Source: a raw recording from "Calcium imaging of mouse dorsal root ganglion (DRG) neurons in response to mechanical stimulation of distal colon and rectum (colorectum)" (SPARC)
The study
Mouse colorectum, spinal nerves and dorsal root ganglia (DRG) are kept alive ex vivo, still connected, in 32–34°C Krebs solution. The colorectum is distended, sheared by fluid flow or exposed to chemicals while one whole ganglion is imaged, to find which DRG neurons respond and where they lie.

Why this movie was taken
It is one of many recordings across ganglia, focal layers and stimuli, not chosen for its content. It shows the T13 DRG of a male, 20.8-week-old mouse (zymosan group). From the file name the stimulus is probably graded colorectal distension (steps from 15 to 60 mmHg); onset times are not recorded. VGLUT2 sensory neurons express GCaMP6f, brighter when calcium rises. Only a small share of a ganglion's neurons serve the colon. Top: widefield fluorescence, reduced in size. Bottom: the same field aligned, showing local rise over baseline relative to surroundings (black none, white 4%), lightly smoothed; it hides field-wide changes, and movement, focus shifts or debris can light it up. 175 frames, 0–34.8 s, about 0.2 s apart; one frame in 12 was kept, so brief events can be missed. Scale not recorded.

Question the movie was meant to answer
Do any neurons in this ganglion change their calcium signal during the recording, and if so which, when and for how long?

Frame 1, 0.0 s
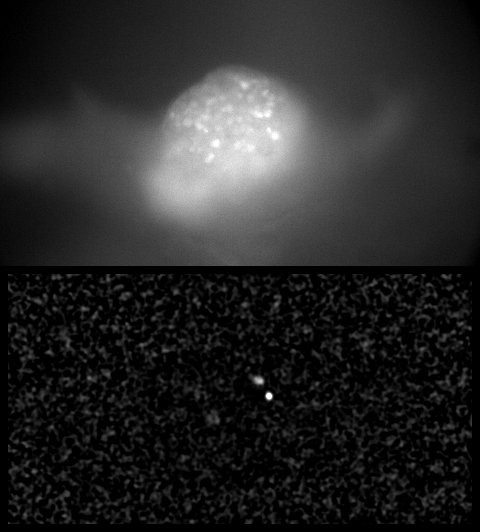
This is a T13 dorsal root ganglion, still wired to the colorectum through its spinal nerve. Its sensory neurons are pseudounipolar: one branch of the axon runs to the periphery and the other toward the spinal cord. Stretch of the gut wall opens mechanically gated channels in colonic endings, and the resulting spikes travel inward and can invade the soma, where voltage-gated calcium channels admit calcium. GCaMP6f in VGLUT2 neurons reports that entry, and its signal fades over hundreds of milliseconds or longer as calcium is cleared. The experiment, probably graded distension, asks which few somata among the many serving other tissues receive this input.

Most of the ganglion is at baseline. Many round somata are resolved in its upper half, but their resting brightness reflects indicator level and focus as well as calcium, so it does not mark them as active. Two neighbouring sites near one flank are already raised, one strongly and compactly, the other more weakly and elongated, perhaps spanning two cells; both lie among bright somata. A third, faint patch is barely above noise. Because the rises began before filming, these neurons may be spontaneously active or already driven; a focus shift is less likely, since most equally bright neighbours stay dark.

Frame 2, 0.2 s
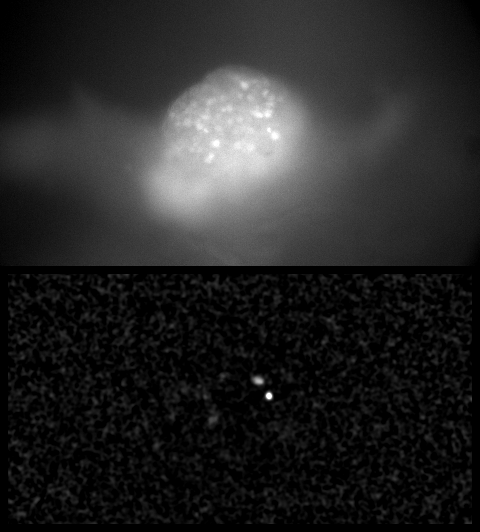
The same two neighbouring sites still hold raised calcium, and no other soma has joined them, so the ganglion's activity did not visibly change in this fifth of a second. Persistence at unchanged positions argues against single-frame noise, but it is too short to separate continued firing from the slow tail of an earlier burst, since GCaMP6f and calcium clearance could carry a signal across this gap with no new spikes. The compact neuron sits at or above the 4% ceiling of the map, so a modest rise or decay there would be hidden; the weaker, elongated site is below that ceiling and holds roughly steady, which suggests its calcium is not falling quickly.

The faint third patch reappears in the same place while the surrounding flicker is lower, making a weak, perhaps out-of-focus, soma somewhat more plausible, though still unproven.

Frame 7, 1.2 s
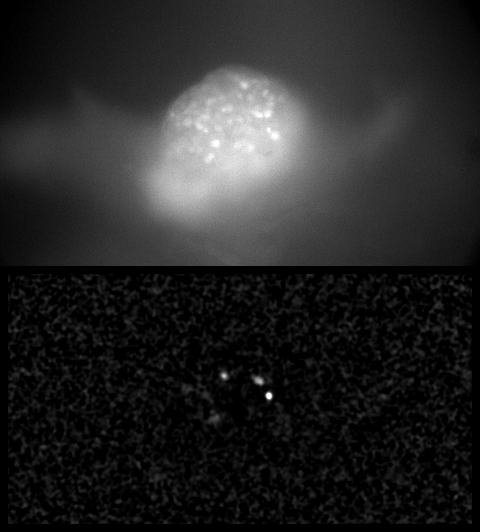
A further neuron has switched on, and it is the first onset caught in this recording. It lies several cell widths from the active pair, toward the middle of the soma-rich region. Its signal was barely above noise at 0.2 s, climbed over the next 0.6–0.8 s and then levelled off near 1.0–1.2 s. A single spike usually drives GCaMP6f to its peak within about 100–200 ms, so this slower climb probably reflects a short train of spikes whose calcium entries add up. Focus drift is less likely, because the pair did not change with it.

The pair is still raised after a full second, the elongated site with little or no decline. This favours continued firing over the tail of one burst, although slow calcium clearance in DRG somata remains possible. The staggered onset suggests separate inputs or thresholds, but cannot tie any cell to distension. The faint patch persists throughout without growing, so it is a real local signal, though not clearly a neuron's response.

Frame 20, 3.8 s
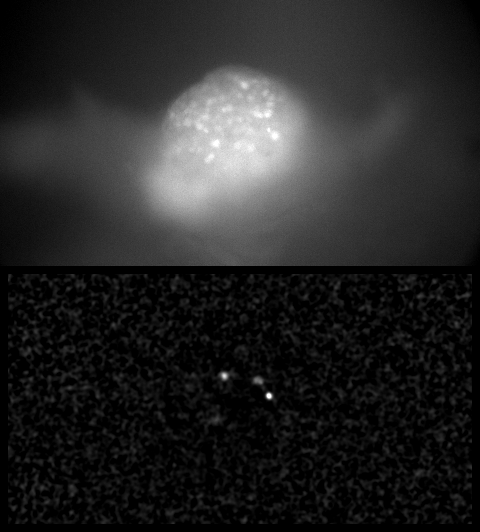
The three active sites have settled into different time courses. The neuron that switched on near 1 s has held its calcium at or slightly above its first plateau for more than 2.5 s. GCaMP6f would fade substantially over that time after one short burst if clearance were normal, so this neuron is probably still firing, though slow somatic clearance could contribute. The elongated site has meanwhile dropped by very roughly a third, about equally along its length, so the decline gives no sign of two somata with separate activity. Its firing has probably slowed, letting pumps and exchangers outpace calcium entry. The compact neuron is losing calcium too: above the map's ceiling, its brightness against the surrounding tissue has slipped by nearly 2% since 0 s, so its spiking may already be thinning.

No new soma has joined, so activity remains sparse. The faint patch nearly disappears at 2.4 s and is back by 3.0 s. The ganglion stays still meanwhile, so movement is a poor explanation; a deep, blurred soma firing intermittently fits better, although the patch is too weak to assign.

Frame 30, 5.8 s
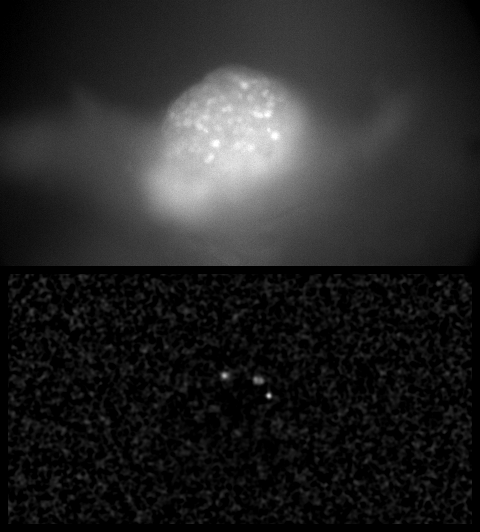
The compact neuron's calcium is now clearly falling. Its soma has shrunk to a dimmer core, no longer well above the map's ceiling, so removal by pumps, exchangers and mitochondria now probably outpaces entry as its firing slows or stops. The fall has steepened since about 4 s, and its earlier part was hidden by the ceiling. The neuron that switched on near 1 s has also slipped slightly below its plateau but remains raised almost 5 s after onset, which suggests spiking that is thinning out, or slow somatic clearance.

The elongated site did not continue its earlier decline. It holds steady or recovers slightly. It can look two-lobed at single moments, but its middle stays the strongest part on average, so whether one or two somata form it remains open. Because it does not fall with the other two, a shared focus change is a less likely explanation for their decline.

The faint patch swelled near 4.2–4.4 s and then sank into noise, so it remains unassigned. No new soma joined.

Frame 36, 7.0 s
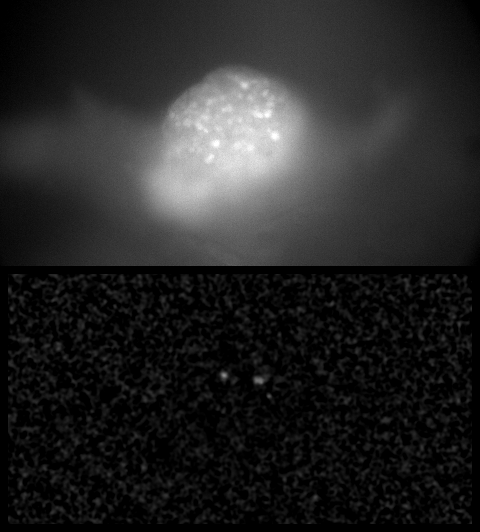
The compact neuron is shutting down. Its calcium keeps falling through the interval and ends, measured above the map's zero, at well under half its 5.8 s level. The decline looks continuous, with no visible rebound, as expected if spiking has largely slowed or stopped and pumps, exchangers and mitochondria are clearing the remaining calcium. A local loss of focus is less likely, because its neighbours stay raised and bright somata nearby remain sharp.

This fall suggests that the signal halves in about a second, but only if the map's zero is the cell's true resting level and no spikes remain. In other mouse DRG somata GCaMP6f returns to baseline within 1–2 s of spikes (PMC6513768). If the other cells clear calcium similarly, the neuron that switched on near 1 s, now only modestly lower than at 5.8 s, is probably still receiving spikes; slower clearance in that cell remains possible. The elongated site also holds, so the cells are switching off independently. No new soma has clearly joined.

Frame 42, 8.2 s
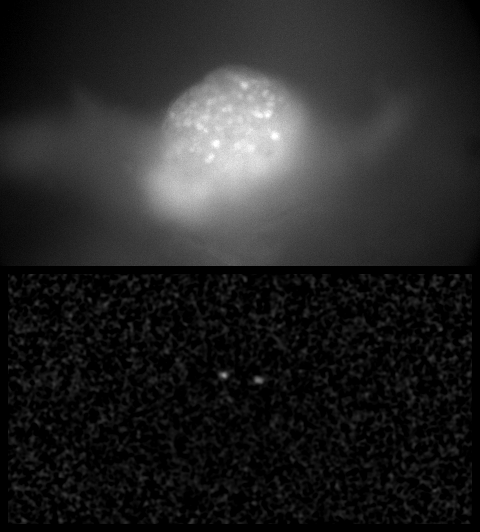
The compact neuron has stopped losing calcium, but it is not shown to be at rest. Its map signal sank into the noise soon after 7.0 s, while its brightness against the surrounding tissue, about 7% lower than at 0 s, has levelled off since about 7.8 s. A zero in the map is only a reference level for this soma, so the levelling could mean full clearance or slow spiking that holds some calcium in the cell.

The neuron that switched on near 1 s remains active. Its signal dipped around 7.4–7.6 s and was back at or just above its 7.0 s level by 8.0–8.2 s. A recovery of this kind, with no net decline more than 7 s after onset, is hard to explain by slow clearance alone, and favours continuing spikes that keep topping up calcium.

The elongated site stays raised, perhaps slightly weaker, and its dim shoulder has faded. That could be one of two adjoining cells quieting or a small focus change. No new soma has joined, so two sites now carry the visible activity.

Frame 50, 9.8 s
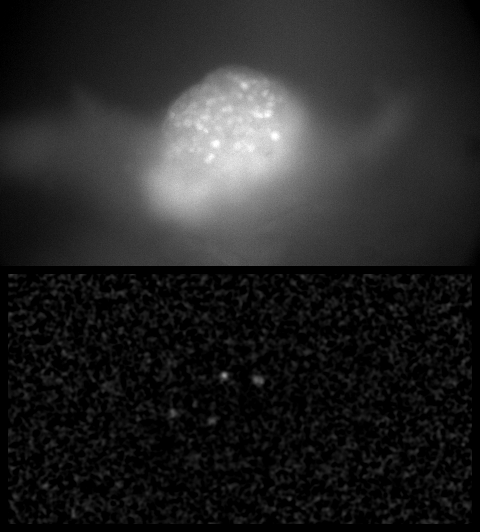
Two weakly active somata join, each at its own time. One, in the lower soma-bearing region, emerges at about 8.2–8.4 s and strengthens to 9.8 s. It overlaps the faint patch of the first 5 s but is more compact and centred a fraction of a cell width away, so it may be that source or a close neighbour. The second, near the opposite flank from the elongated site, rises from about 9.2 s and stands clear by 9.6–9.8 s. A fluctuation between them is no stronger than noise elsewhere. Both somata report a smaller calcium rise than the earlier cells, consistent with a few spikes or with lying out of focus.

The ganglion hardly moves over this interval, so a focus or alignment shift is a poor explanation, and somata at both places are also active in another recording of this ganglion at a different focal layer. Their onsets, about a second apart, could follow a shared drive, but stimulus timing is unknown.

The neuron that switched on near 1 s holds its plateau, so it is probably still firing. The elongated site also persists, slightly broader again, and the compact neuron stays at the map's zero.

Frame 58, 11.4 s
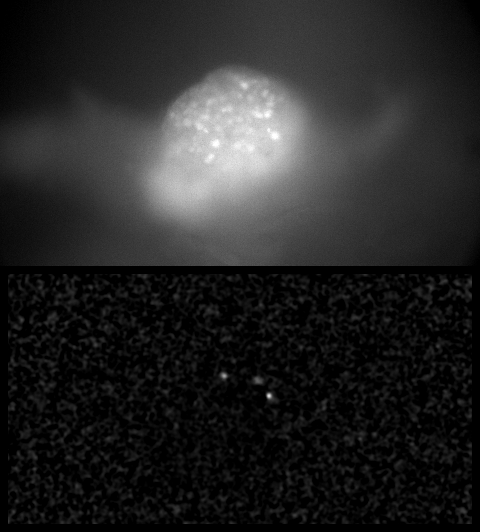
The compact neuron is taking in calcium strongly again. The new signal lies on its former position to within a small fraction of a cell width, so this is almost certainly the same soma. It is at most faint at 10.0 s, clear by 10.4 s, and climbs unevenly to near the map's ceiling by 11.4 s. A rise lasting well over a second exceeds a single-spike transient, so repeated spikes are probably adding calcium faster than the soma clears it. A weak shoulder by 11.2 s could be an adjoining cell or scattered light.

The two somata that joined last have gone quiet one after the other: the one on the opposite flank fades by 10.4 s, about a second after it rose, and the one in the lower region by about 11.0 s, after more than two seconds. Their separate endings argue against a single shared drive and fit brief, independent spiking. The neuron that began near 1 s and the elongated site both remain raised but slightly weaker, so the new rise is local rather than ganglion-wide.

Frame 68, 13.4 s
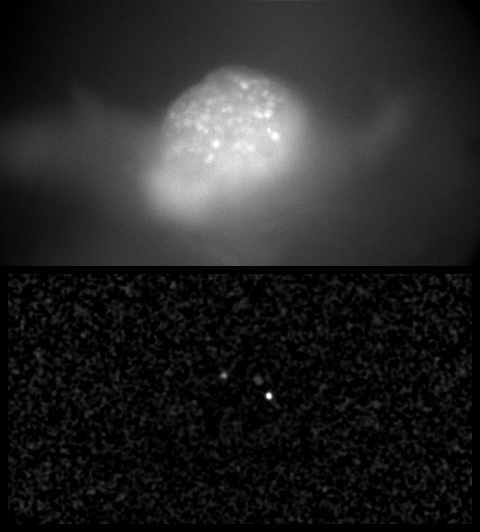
The reactivated neuron keeps gaining calcium: its soma passes the map's ceiling by about 11.8–12.0 s and stays there to 13.4 s. Its brightness against the surrounding tissue still climbs, more slowly toward the end, as if calcium entry and removal are coming into balance. Because DRG somata usually clear GCaMP6f signals within 1–2 s of spikes (PMC6513768), this points to ongoing spiking rather than one burst. The weak shoulder did not brighten with it and has faded, so scattered light from this soma is a poor explanation; an adjoining cell that briefly fired, or slight movement, fits better.

The elongated site has weakened further and looks rounder, while the neuron that began near 1 s holds, dipping slightly at the end. These different directions argue against a shared focus change and for separate firing.

On the opposite flank, the soma seen near 9.6 s is active again. It rises at the same position from about 11.6 s, peaks near 12.2 s at least as strongly as before, and has nearly faded by 13.4 s. Its signal is small, but the exact repeat makes a weakly firing or out-of-focus neuron the likeliest source.

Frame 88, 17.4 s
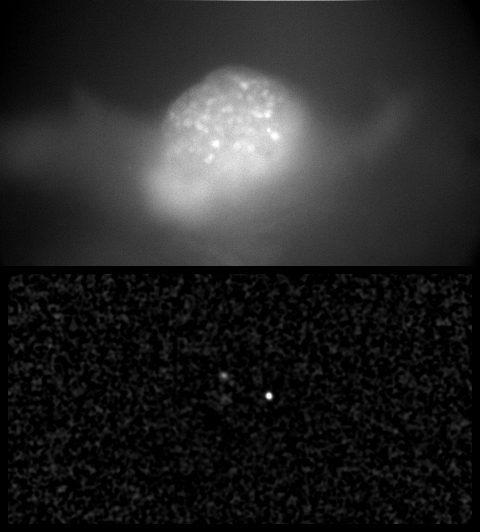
The elongated site keeps losing calcium at a slow, even pace, while its strong neighbour stays loaded. Its signal is still visible at 14.8 s, weak by 15.4 s, and close to the map's zero by about 16.8 s, but a trace remains above noise when followed over time, so it has faded rather than fallen silent. Decline this gradual cannot be clearance alone; its firing is probably thinning. A shared focus change is a poor explanation, because the two other active somata remain sharp and raised.

The reactivated neuron has stayed above the map's ceiling for more than 5 s. Beneath that ceiling its calcium crept up to a maximum near 16 s and has since begun to slip, so its sustained spiking is probably just past its peak. The neuron that began near 1 s dips around 16.0 s and recovers, with little net loss after 16 s, which still favours ongoing spikes.

On the opposite flank, the weakly active soma rises a third time, peaking near 14.4 s and gone by 15.4 s. Its peaks at about 9.8, 12.2 and 14.4 s come just over 2 s apart, which suggests short repeated bouts of firing; the ganglion's position does not change with them. Another faint patch a few cell widths from the long-active neuron at 17.4 s is too new to interpret.

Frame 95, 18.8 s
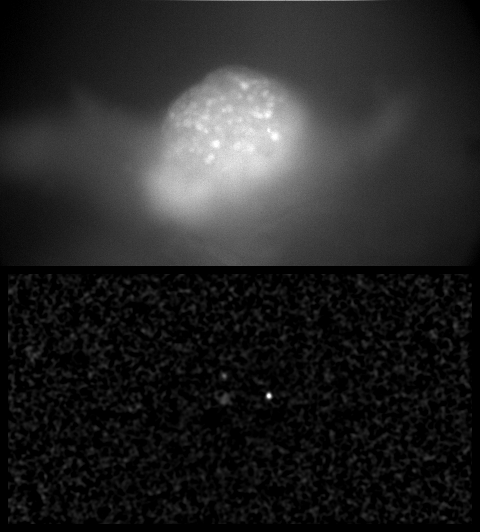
Both strongly active neurons are now losing calcium, while a weak signal nearby persists and grows. The neuron active since about 1 s holds to about 18.0 s, then dims to well below its 17.4 s level by 18.8 s. Its spiking has probably slowed, so clearance is outpacing entry, but it has dipped and recovered before, so this may not be its end. The reactivated neuron still looks saturated in the map, but its brightness against the surrounding tissue has dropped by about 1.5% since 17.4 s, so its long train is probably weakening too. Its saturated core has narrowed slightly, as expected.

The adjacent patch, too new to judge at 17.4 s, stays in place, fluctuates, and is modestly stronger by 18.6–18.8 s. It is broader and more diffuse than the other active sites, which would fit a deeper, out-of-focus soma gaining calcium over about a second; a compact soma at this place is active in another recording of the ganglion at a different focal layer. The tissue shifts very slightly near 18.2 s, so movement may contribute, but the patch was there before the shift.

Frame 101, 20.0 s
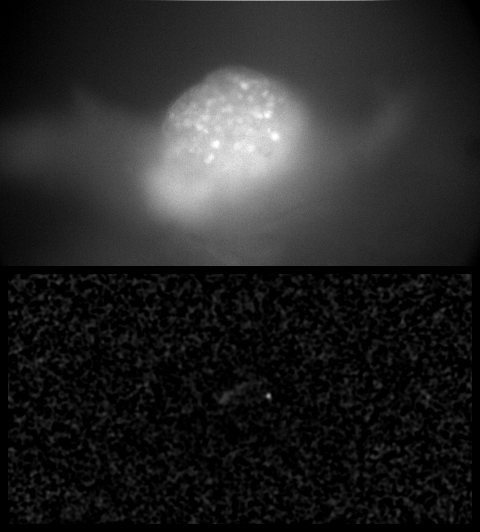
Both strongly active neurons go on losing calcium. The one active since about 1 s sinks to the map's zero by about 19.4–19.8 s, so its firing has slowed markedly after some 18 s. Its brightness against the surrounding tissue, however, has only returned to what it was at 0.0 s, when it may not have been at rest, so silence is not established. The reactivated neuron stays bright at first, then shrinks and dims from about 19.4 s, leaving a core below the map's ceiling at 20.0 s. Its long train has probably slowed or stopped, with pumps and exchangers catching up.

The diffuse patch stretches into a faint band reaching toward the reactivated neuron, crossing several cell widths. A single soma would not lengthen this way, so if a deep soma started the patch, something else has been added: other blurred cells, or slight tissue movement. Spikes cross that distance within milliseconds, so the slow spread is not axonal conduction. Movement alone is unlikely to explain the paired dimming, because resting somata stay resolved and keep their brightness.

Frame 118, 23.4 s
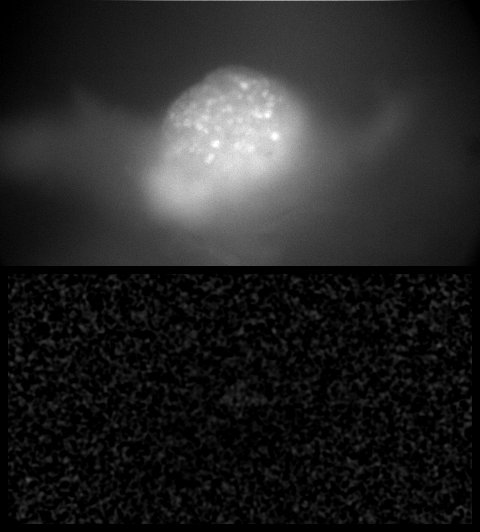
The reactivated neuron empties most of its calcium load, leaving no strong signal in the map. The calcium does not drain smoothly: it drops to about 20.8 s, recovers partly by 21.6 s, is still clear at 22.2 s and is lost in the noise by 22.8–23.0 s. The rebound probably reflects a last short burst of spikes that briefly outpaced clearance, although slight movement of a small soma could also produce it. Its brightness against the surrounding tissue falls for nearly 2 s after the rebound, taking about a second to halve, and ends close to its 8.2 s level. If the cells clear calcium at similar rates, their long plateaus required continuing spikes.

The neuron active since about 1 s is at the map's zero but has stopped declining: its brightness holds at or slightly above its level at 0.0 s. Slow residual firing or a raised resting level would both fit.

The faint band breaks up into a broad, weak haze across several cell widths, which favours movement or out-of-focus material over a firing neuron. At the opposite flank, the weakly active soma is raised again from about 20.8 to 23.0 s, its longest bout so far. With stimulus timing unknown, the decline of the strong cell could be the end of a stimulus, adaptation or spontaneous slowing.

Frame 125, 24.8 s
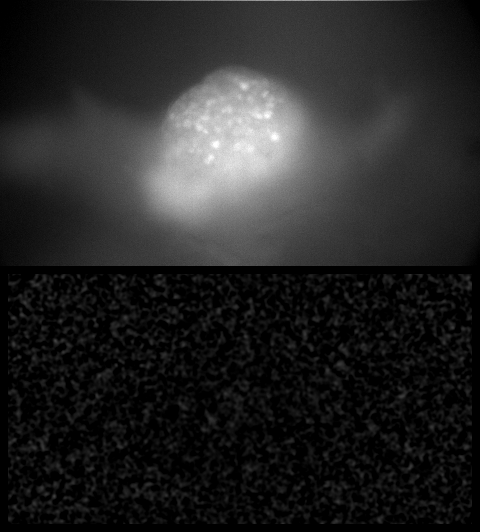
The ganglion is quiet but not silent. The neuron active since about 1 s makes a small, smooth gain, rising just out of the map's noise near 24.0–24.4 s and slipping back by 24.8 s. This looks like a few spikes in a cell that never lost all its calcium, since its brightness has stayed at or slightly above its 0.0 s level. The reactivated neuron rests at its lowest level so far until about 24.2 s and then begins to gain again, still barely above noise at 24.8 s. A small signal also returns in the lower soma-bearing region from about 23.2 s, at the place of the soma active near 9.8 s, and holds to the end of the interval. Bright somata remain sharply resolved without any local rise, which shows again that resting fluorescence is not a sign of firing.

The weak haze in the middle of the soma-rich region lingers to about 24.0 s and then sinks into the noise by 24.8 s. Its breadth still favours slight movement or out-of-focus material, although calcium draining from several deep, blurred neurons cannot be excluded.

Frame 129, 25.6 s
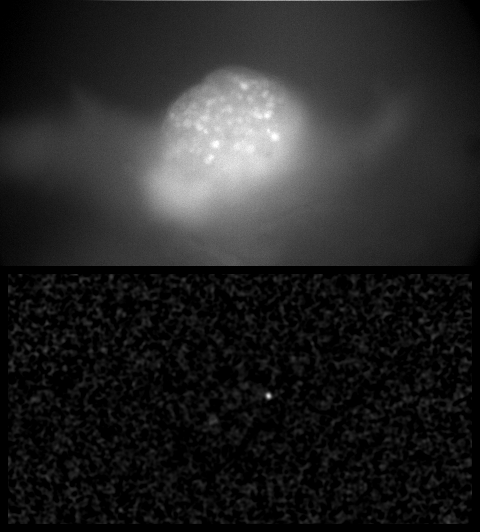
The reactivated neuron fires again while the neuron active since about 1 s finally lets its calcium go. In the first, the signal lies at the same position as before, is clear by 25.2 s and climbs at each step to near the map's ceiling by 25.6 s. The rise, under way since about 24.4 s, outlasts a single-spike climb, so several spikes are probably adding calcium faster than pumps and exchangers remove it, and the cell fires in repeated bouts.

The second neuron loses about 2% of its brightness in 0.8 s and drops well below its level at 0.0 s. It was therefore already raised when filming began, and the map's zero had hidden calcium it still held after 20 s. Its residual firing has probably slowed or stopped.

The ganglion shifts slightly, by well under a tenth of a cell width, at about 24.8 s. Movement is a weak explanation for these opposite changes, because the rise began earlier and resting somata change by less than 1%. A tug on the nerve, from gut contraction or a pressure step, is possible but unrecorded. The weak, compact site in the lower soma-bearing region persists and strengthens slightly through the shift.

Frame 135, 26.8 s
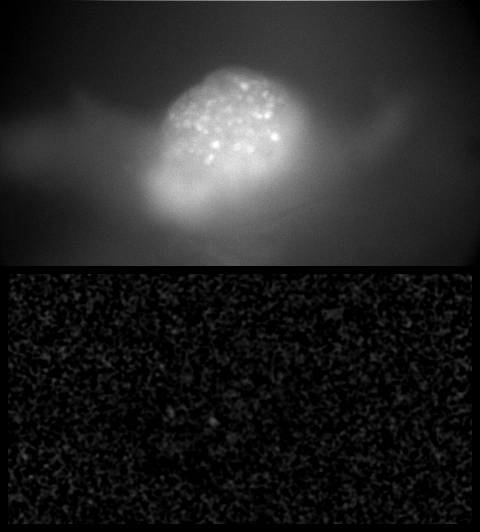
The reactivated neuron is emptying again after a brief bout. Its calcium peaks near 25.6 s and falls at every step, leaving only a trace in the map by 26.6 s and little above noise by 26.8 s. This smooth fall without a plateau fits a short burst that stopped, leaving pumps, exchangers and mitochondria to clear the calcium. Measured against its level just before the bout, the signal halves in about 0.9 s, an estimate for soma and indicator together, so its earlier plateau of several seconds required continued spiking.

The neuron active since about 1 s loses a little more brightness to 26.4 s and then recovers slightly, all below the map's zero, as if its firing has become very sparse.

The weak site in the lower soma-bearing region becomes more compact and slightly brighter by 26.8 s. The ganglion's shift at 24.8 s did not alter it and it sits where a soma was active near 9.8 s, so a weakly firing neuron is now more plausible than an alignment residue. The soma on the opposite flank also rises again from about 26.6 s; other faint patches, including ones outside the ganglion, are noise.

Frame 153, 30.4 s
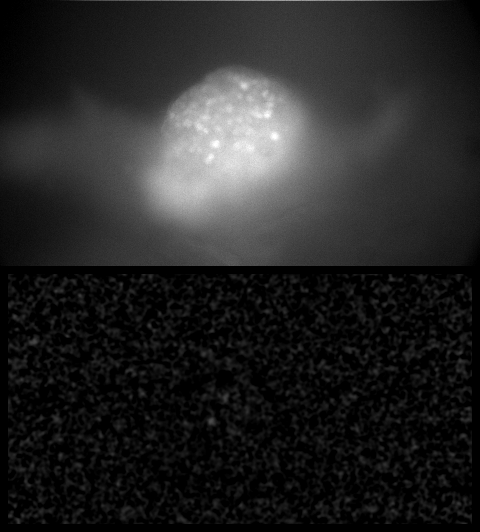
Two neurons finish unloading their calcium below the map's zero, while one weak, compact signal persists. After a small recovery near 27.0 s, the neuron active since about 1 s fades to about 1.3% brighter than the end of this interval's trend by 28.0 s and hardly changes from 29.6 s. The reactivated neuron also sinks, below its trough at 8–9.6 s, so that earlier pause was not full rest. Resting somata keep their brightness, so bleaching or focus is a poor explanation; firing in both cells has probably become very sparse or stopped.

The site in the lower soma-bearing region weakens around 28.6 s, then recovers and is still present at 30.4 s. The ganglion shifts back at about 29.6 s without a matching step in this signal, so a neuron firing slowly fits better than alignment residue, although it lies beside a bright resting soma. With clearance in about a second, a rise lasting several seconds would need repeated calcium entry.

The soma on the opposite flank stays raised to 27.4 s and fades by about 28.2 s, one more short bout. Another faint site appears only around 28.6 s, and weak haze returns by 29.8 s; neither is strong or lasting enough to count as recruitment.

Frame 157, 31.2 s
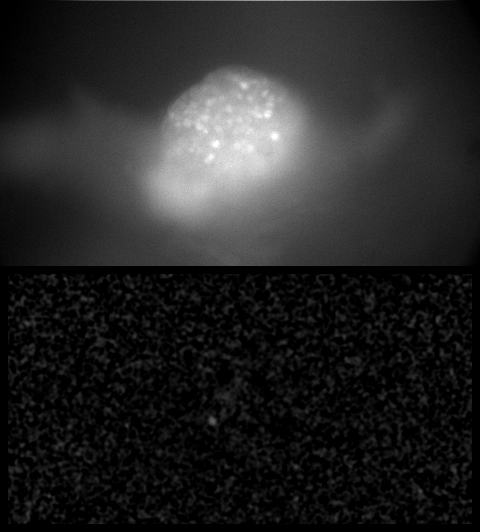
The one persistent weak signal strengthens, while the neurons that fired strongly earlier stay low. The compact site in the lower soma-bearing region is level to about 30.9 s and about a quarter brighter by 31.2 s, though still far below the map's ceiling. A few extra spikes could have added calcium faster than pumps and exchangers removed it. The step is not much larger than the flicker, but the site has held its place through the earlier tissue shifts, so a slowly firing neuron is the likelier source even though it lies against a bright resting soma.

The nearby haze tightens to a compact spot at 30.6–30.8 s, at the place of the patch seen from 17.4 s, then spreads and weakens by 31.2 s. A deep, blurred soma firing briefly would fit, as would slight movement. The darker patches near it are the earlier active neurons themselves: the long-active cell, the elongated site and the reactivated cell now read below the map's zero, which confirms that this zero lay above their resting level. None of the three has visibly restarted.

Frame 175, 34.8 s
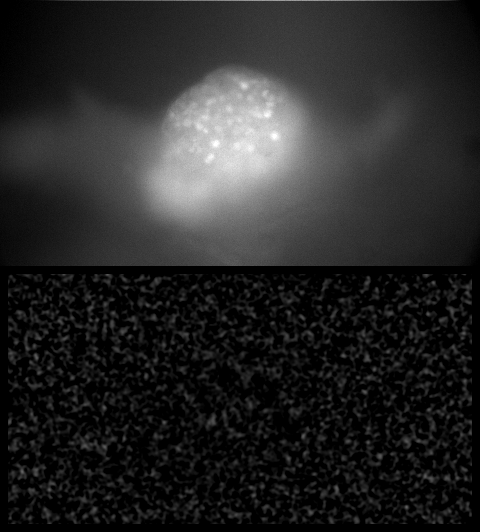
The ganglion ends the recording with only a weak signal left and none of the strong responders restarting. The compact site beside a bright resting soma stays above its 30.4 s level and is still present at 34.8 s, when noise rises everywhere and makes it hard to see. With clearance in about a second, holding calcium this long needs sparse, continuing spikes; a small alignment residue cannot be fully excluded. On the opposite flank, the intermittently active soma makes one more short rise near 32.6 s. The nearby haze fades by about 32.4 s, and the elongated site still drifts slowly down.

Overall, three sites carried the strong activity. The compact neuron was loaded from the start to about 7 s, again from 9.8 s to about 23 s, and briefly from 24.4 to 27 s. Another neuron rose from 0 to 1 s, held a plateau to about 18 s, kept part of its calcium to about 25 s and then let it go. The elongated site faded gradually throughout. Two weaker somata fired at their own times. This independent timing suggests separate firing, but without stimulus times, distension-driven and spontaneous activity remain indistinguishable.

